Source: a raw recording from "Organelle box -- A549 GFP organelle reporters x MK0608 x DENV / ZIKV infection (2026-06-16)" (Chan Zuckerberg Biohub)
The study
Live human lung adenocarcinoma A549 cells, carrying one GFP organelle marker and one mCherry virus reporter per well, are left uninfected or infected with dengue or Zika virus, with the replication inhibitor MK-0608 or its solvent DMSO.

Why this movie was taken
It is one of 16 fields of well C4 (Zika virus plus DMSO), part of a set that also has Zika plus MK-0608 (30 µM) and uninfected wells with either treatment. Fields of one well may overlap and are not independent replicates. Top left: GFP-SEC61B (endoplasmic reticulum), maximum projection that may not span the whole cell depth. Top right: label-free phase, one plane. Bottom left: mCherry pAL17, a ZIKV translocation sensor; from general knowledge, not the record, such sensors are ER-anchored and move to the nucleus when cut by viral protease. Bottom right: merge, GFP green, mCherry magenta. Spinning-disk confocal, 0.353 µm per pixel, four frames at 0, 6, 12 and 18 h after the first; filming began a few hours after virus was added, dose not given. Fixed contrast, gamma 0.7; bright parts can saturate. No bleaching, drift or focus correction. Cells can move, divide or detach unseen between frames.

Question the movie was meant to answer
Do the ER marker, the virus sensor and the cells' appearance change over 18 h in this well, and if so when and in which cells?

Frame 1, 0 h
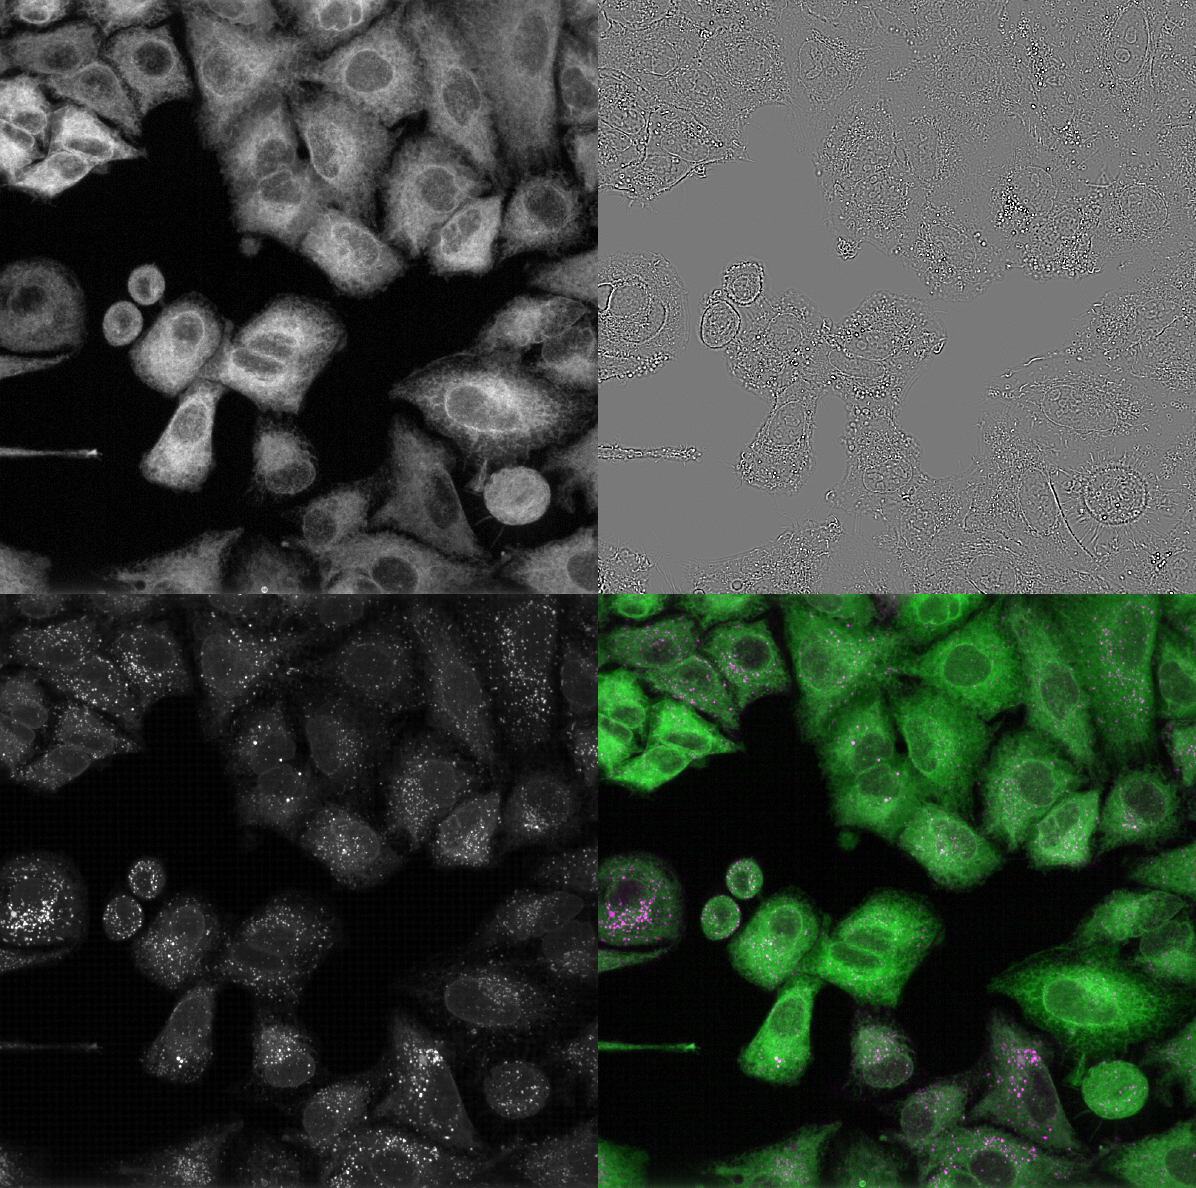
The A549 cells form a patchy epithelial sheet in which the endoplasmic reticulum (ER) is both a normal factory and the organelle Zika needs. SEC61B belongs to the channel that passes new proteins into the ER. Here it marks a network that is densest around the nucleus, continuous with the nuclear envelope and thinning toward the cell edge. From other work, Zika translates its polyprotein at this membrane, cuts it with NS2B-NS3 protease and folds the ER into replication compartments. The sensor should exploit that cut, releasing mCherry to the nucleus. With only DMSO present, replication is not blocked by drug.

A few hours after virus addition, most cells look intact: spread, with clear nuclear rims and no obvious collapse of the ER into one perinuclear mass. Sensor signal lies mainly in cytoplasmic puncta, probably lysosomes or aggregates holding mCherry, over a faint diffuse pool that also outlines many nuclear envelopes, as an ER-anchored protein should. Some nuclei carry weak signal, but uninfected wells show the same at this time, so background leak is enough to explain it and protease activity is not evident yet. Expression of both markers varies between cells, so each is best judged against itself. The round cell with retraction fibres has lost its nuclear outline and is probably in mitosis; the small round pair may be recent daughters or detaching cells. Rounding alone does not show infection.

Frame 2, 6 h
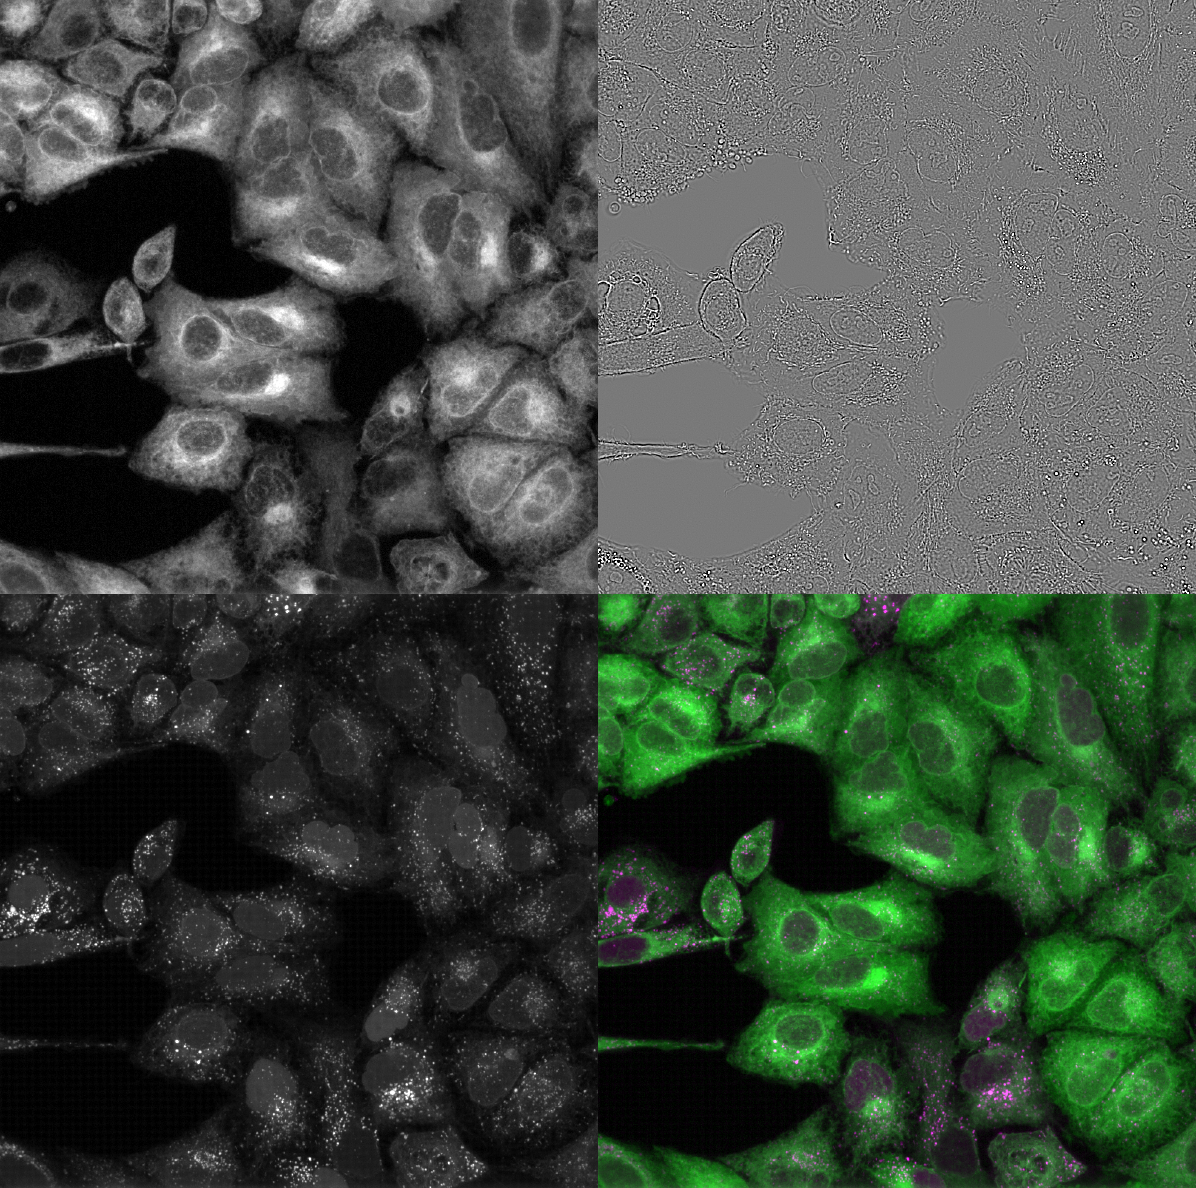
Viral protease has probably become active in a few cells: the sensor's mCherry now fills their nuclei evenly, while the cytoplasmic puncta remain. The large cell at the left edge is the clearest case, because its nucleus was no brighter than its cytoplasm at 0 h and is now about twice as bright. This fits NS2B-NS3 freeing mCherry from the ER for nuclear import. Across the whole field the rise is still small, and weak nuclear signal is also common in uninfected wells at this time, so only such clear cells can be called.

The ER is also reorganising. In several cells, SEC61B gathers into a dense patch on one side of the nucleus, which is often indented there, while the rest of the network stays spread. Two of the three cells beside the small pair have this patch although their nuclei are hardly brighter than their cytoplasm, so ER gathering does not have to wait for strong sensor release. Zika probably draws membrane into a juxtanuclear replication zone, though cell thickening could add brightness. The response is uneven: the cluster of four at lower right has a mostly ordinary network, with only a soft patch in the upper two, and weak nuclear signal, perhaps reflecting later or no infection.

The cells remain attached and have moved to narrow the gaps, as uninfected A549 cells also do. The small round pair has elongated, which argues against detachment. The rounded cell is gone and two neighbours of the cluster lie in its place, probably its daughters, though division was not captured.

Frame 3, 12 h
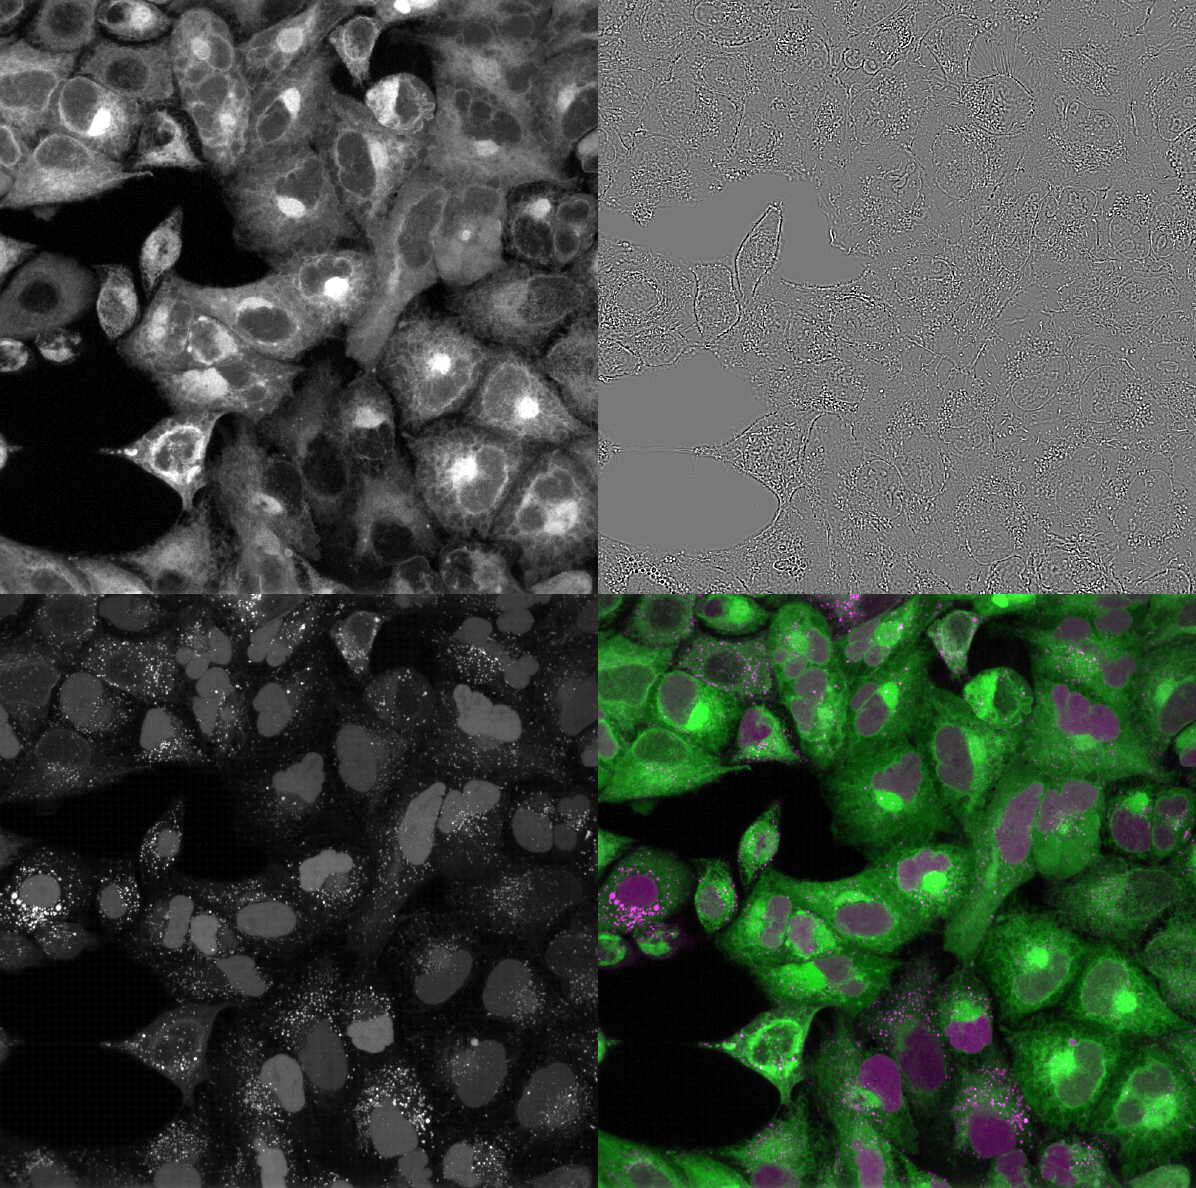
Infection has become evident in most of the sheet, probably as cells infected at about the same time mature at different speeds, although new infections cannot be excluded. In cells that can be followed, nuclear mCherry roughly doubles while the diffuse cytoplasmic signal falls by almost half. This points to transfer from ER to nucleus rather than simply more sensor, as viral protease would cause. The small pair's nuclei have switched on too.

The ER has been drawn into one compact, very bright SEC61B mass beside each of many nuclei, while the peripheral network persists, so this is a local gathering rather than whole-ER collapse. Many nuclei are notched around the mass; in Zika-infected astrocytoma cells, nuclei likewise become bean-shaped beside the viral ER compartment [PMC8699624]. In infected A549 cells, replication vesicles cluster at the microtubule-organising centre inside a vimentin cage [PMC13288479], which probably explains the one-sided position. In HeLa cells, however, Zika compartments moved without needing microtubules [PMC10754076].

The cluster of four now has these masses and nuclei that stand out from their cytoplasm, favouring delayed infection over none. Some upper-left cells still have dim nuclei and an ordinary ER.

Some cells probably keep dividing. The left cell of the trio has been replaced by two sensor-positive cells sharing a straight border. Two rounded bodies replace the slender left-edge cell; sensor is diffuse through them, as expected if they had just left mitosis, though injury is possible. The cell below the trio has narrowed to a triangle but stays attached, with an irregular ER ring. A rounded cell near the top holds an ER mass against a nucleus dark for sensor. None of these is clear damage.

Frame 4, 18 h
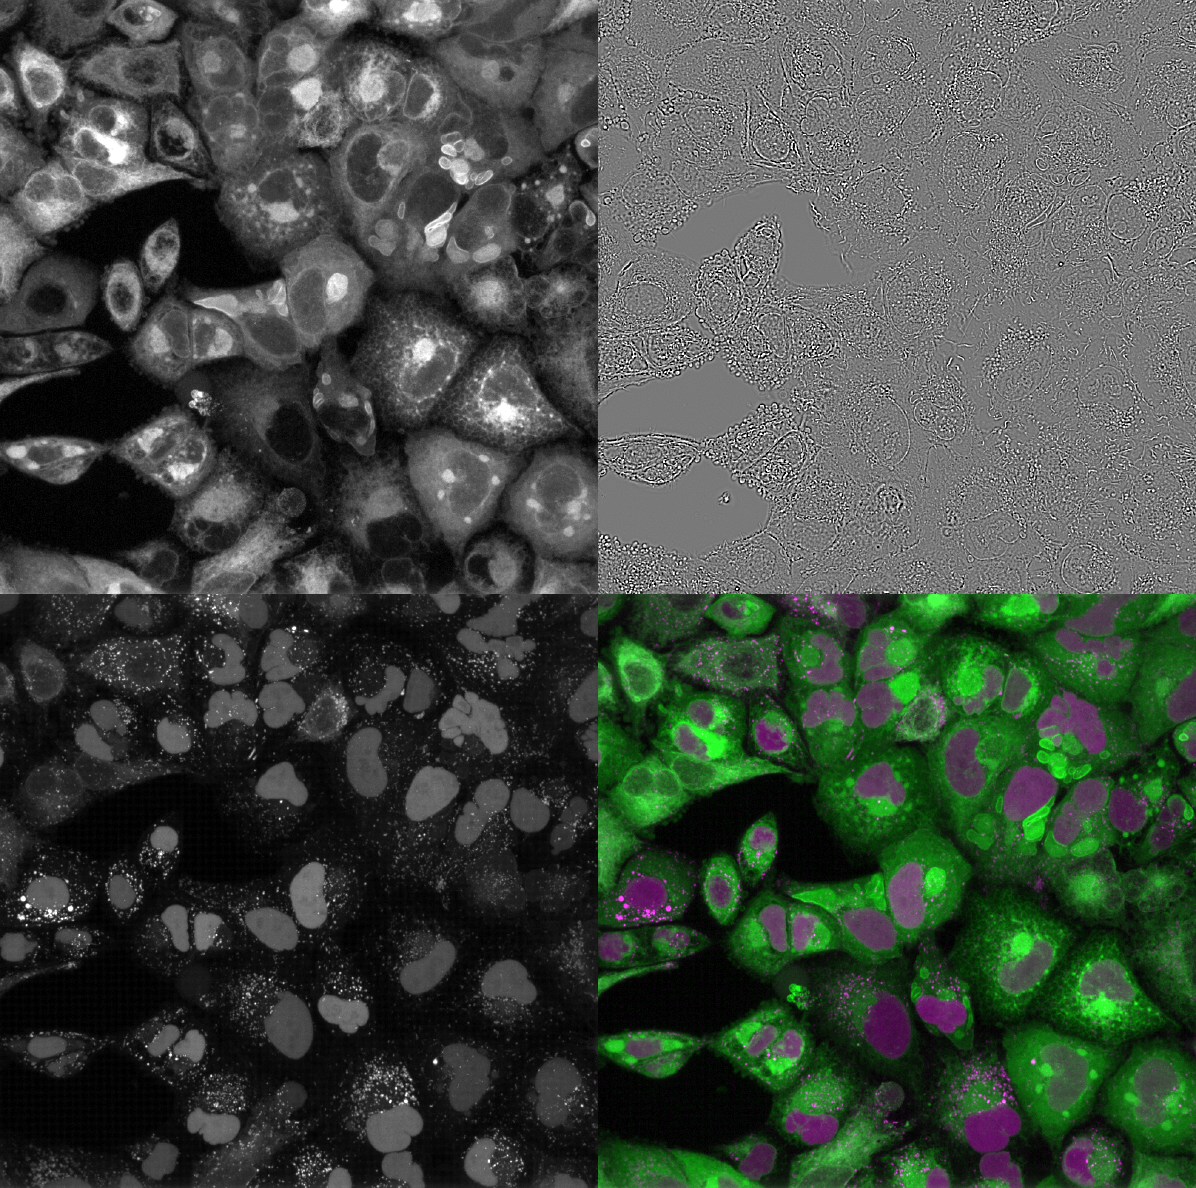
Some infected cells have moved from gathering ER to remodelling it. In the group right of the upper gap, SEC61B now outlines sharp-edged, often rimmed ovals and slabs beside sensor-filled nuclei. A long slab and a folded stack have replaced the mass in the trio's upper cell, and a small cell nearby carries rimmed ovals. These are probably stacked, whorled or swollen ER. In other cells, strong ER stress alone makes Sec61-containing whorls [PMC8026990], so stress as well as viral membrane remodelling could build them, and overexpressed SEC61B could contribute. In the cluster of four, two cells now have several globules instead of one mass, while the other two keep a mass amid a coarser, speckled network.

Viral protease activity still appears to be reaching new cells. Where the triangular cell lay with sensor spread diffusely, a cell body now holds two strongly sensor-positive nuclei. The two rounded bodies at the left edge have given way to an elongated profile with two positive nuclei, so those cells probably survived and respread. In cells already positive, nuclei brighten further and the diffuse cytoplasmic signal drops again, as continued cleavage would do. Several upper-left nuclei remain dim, so infection looks asynchronous or incomplete.

Overt death is limited. The trio's lower cell is missing, and ER-bright fragments beside a dim round body lie where it was, perhaps its remains; its upper neighbour and the sensor-positive pair are still attached.

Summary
Zika makes and cuts its polyprotein at the ER, so one organelle serves both cell and virus. SEC61B reports how that membrane is arranged; the pAL17 sensor should report viral protease by sending mCherry to the nucleus. At 0 h the A549 cells had spread ER networks, punctate cytoplasmic sensor and only the weak nuclear signal also seen without virus. By 6 h a few nuclei had clearly filled, and some cells had gathered ER beside the nucleus. Between 6 and 12 h came the main switch: most nuclei turned positive as the cytoplasmic sensor pool fell, many cells had a compact ER mass at a notched nucleus, and the late-responding cluster of four joined in. By 18 h nuclear mCherry was stronger in many cells, and in a subset the ER had diversified into rimmed plates, globules or speckled networks. This fits asynchronous infection in which protease activity and membrane gathering precede coarser remodelling. Some cells probably still divided, most stayed attached, and overt death was limited by 18 h.

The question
All three readouts change. Nuclear sensor rises first in a few cells by 6 h, clearly in the left-edge cell, and in most by 12 h; several upper-left nuclei stay dim at 18 h. Nuclei standing well above their cytoplasm numbered about 21, 24, 59 and 78 at the four times (lobes may count separately), but did not increase overall in three uninfected fields (20 to 13, 13 to 10, 25 to 14 from 0 to 18 h). Diffuse cytoplasmic sensor fell here and rose there. The ER begins gathering at 6 h, forms compact masses by 12 h, and forms plates or globules in a subset by 18 h; uninfected fields kept spread networks. A second Zika field of this well changed similarly. One Zika field with MK-0608 changed little until 18 h, when some nuclei and ER masses appeared, fewer than here. The changes therefore follow virus exposure, and the drug probably delays rather than abolishes them, although few fields and one well per condition were compared.

Cell appearance changes least. Gaps also closed in uninfected wells, often more fully, so closure is not a viral effect. Six-hour gaps prevent exact onset times and secure tracking of mobile cells.

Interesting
1. Sensor entry and ER gathering can separate. The left-edge cell has a sensor-positive nucleus from 6 h but never shows a compact SEC61B mass, while two cells of the trio had ER patches at 6 h with almost no nuclear sensor. Mass formation and sensor release may depend on marker level, cell state or viral load. I am fairly sure of the mismatch, not its cause. Test: stain NS3, double-stranded RNA and an endogenous ER protein, and sort cells by GFP level.

2. Plates and globules may be late states of the ER mass. In the cluster of four, all had masses at 12 h; two had globules at 18 h. Stress-induced whorls, which can contain the Sec61 complex [PMC8026990], swollen cisternae or overexpression artefact are all possible; confidence is moderate for the sequence, low for identity. Test: faster imaging, then correlative electron microscopy, with infected cells lacking GFP-SEC61B.

3. Many nuclei become notched, lobed or apparently paired. ER masses may press on them, as bean-shaped nuclei beside Zika compartments in other cells suggest [PMC8699624]. Yet lobed nuclei also occur in uninfected wells, and recent division probably explains some pairs. Notching around a mass is clear; its cause, and how much lobing is viral, are uncertain. Test: image DNA and lamin in three dimensions, track divisions, and perturb microtubules or vimentin.

